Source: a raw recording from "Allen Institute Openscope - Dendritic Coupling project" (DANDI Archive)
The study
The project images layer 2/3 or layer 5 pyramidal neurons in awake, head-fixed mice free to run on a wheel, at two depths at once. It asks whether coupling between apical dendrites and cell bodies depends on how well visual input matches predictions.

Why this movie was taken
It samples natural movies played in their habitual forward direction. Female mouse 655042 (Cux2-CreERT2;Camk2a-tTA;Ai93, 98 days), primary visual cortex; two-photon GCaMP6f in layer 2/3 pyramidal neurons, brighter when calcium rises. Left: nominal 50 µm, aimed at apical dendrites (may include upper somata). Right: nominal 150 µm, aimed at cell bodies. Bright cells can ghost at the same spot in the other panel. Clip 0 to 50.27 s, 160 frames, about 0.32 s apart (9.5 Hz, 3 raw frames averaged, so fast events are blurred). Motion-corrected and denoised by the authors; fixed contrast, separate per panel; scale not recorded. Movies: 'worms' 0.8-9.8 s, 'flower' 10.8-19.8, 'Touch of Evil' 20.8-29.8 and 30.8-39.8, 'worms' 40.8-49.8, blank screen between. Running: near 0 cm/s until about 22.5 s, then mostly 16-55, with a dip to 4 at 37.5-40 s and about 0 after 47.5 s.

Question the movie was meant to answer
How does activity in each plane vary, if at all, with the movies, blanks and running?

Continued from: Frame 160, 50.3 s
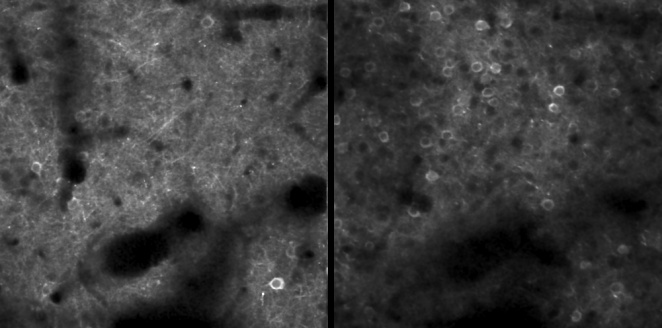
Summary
Layer 2/3 pyramidal neurons spike sparsely, and the calcium that enters their somata and dendrites brightens GCaMP6f. Here, small sets of cells took turns firing over a diffuse neuropil signal that rose and fell by several percent at both depths together. One deep neuron began brightening by 0.6 s, fired through most of the first 'worms' with a dip at 5.4-6.0 s, and faded from the offset; it saturated again in both 'Touch of Evil' showings (27.5-28.1 and 32.2-32.9 s). An upper layer 2 neuron burst repeatedly: in 'worms' (3.2-3.5 and 6.6-7.6 s), 'flower' (13.9 and 16.4 s), in the blank before 'Touch of Evil' (20.6 s) and within both its showings (26.9-27.5 and 37.0-37.6 s). Calcium lit its soma, main dendrite and, in larger bursts, fine branches, probably through backpropagating spikes; thin branches cleared first. Other dendrites activated in groups without a traceable soma, most widely in a surge at 26.2-26.9 s and in a chain at 46.8 s. Deep somata fired briefly or for seconds, for example beside a vessel at 34.1-35.4 s. By 50.3 s most cells were near baseline.

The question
The movie answers this only partly. Both planes varied mostly cell by cell, with a shared swing in neuropil. In other work such neuropil signals reflect many axons and dendrites and are coherent over hundreds of micrometres (PMC5519560); crosstalk and scattered light may add to the match between planes here. The swing was highest in the first 'worms' (about 8.5 s) and in the first 'Touch of Evil' (about 27 s) and lowest in the repeated 'worms' (about 45 s). It showed no consistent step at onsets or offsets and did not follow running. 'Flower' had the fewest events at both depths, but was shown once. Scene locking is not established: the upper neuron burst about 6.1-6.2 s into both 'Touch of Evil' showings, yet the surge at 26.2 s did not return near 36.2 s, the deep responder fired at different times (6.7 and 1.4 s in), and shallow activity matched at least as well between the first 'worms' and the first 'Touch of Evil', different movies, as between repeats. V1 responses to repeated natural movies are known to be sparse episodes that are variable across trials (PMC8397750), so two showings are few. Cells also fired in blanks (10.4, 20.6, 30.4, 40.5 s), and running onset recruited few. 'Worms' was first shown at rest and repeated mostly during running, 'flower' only at rest and 'Touch of Evil' almost entirely with running, so movie and movement are confounded.

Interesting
First, calcium reached different extents of the upper neuron's arbor. Fine branches and a segment beyond the distal fork lit at 13.6 s but not at 16.4 s, when the soma was almost as bright; that distal segment lit at 20.6 s with a much dimmer soma. Variable backpropagation through branch points (PMC13050696), spike number or dendritic inhibition may set the spread. I am fairly sure of the difference, unsure of the cause. Faster imaging with somatic recording, then silencing dendrite-targeting interneurons, would test it.

Second, the forked process beside the descending vessel and a field-edge process lit together in seven episodes (7.3, 8.5, 10.4, 27.2, 30.4, 37.3 and 47.7 s), with nearly identical time courses (correlation 0.97). They very probably share one parent, perhaps with its soma outside both planes. A z-stack or single-cell labelling could trace it.

Third, the deep responder fired for about nine seconds with the first 'worms', strongly in both 'Touch of Evil' showings, and only briefly, at 49.3 s, in the repeated 'worms'. It is therefore not a fixed 'worms' cell; spontaneous episodes, adaptation or behavioural state could explain this. Many repeats balanced across rest and running, with unsaturated traces or electrophysiology, would separate these.

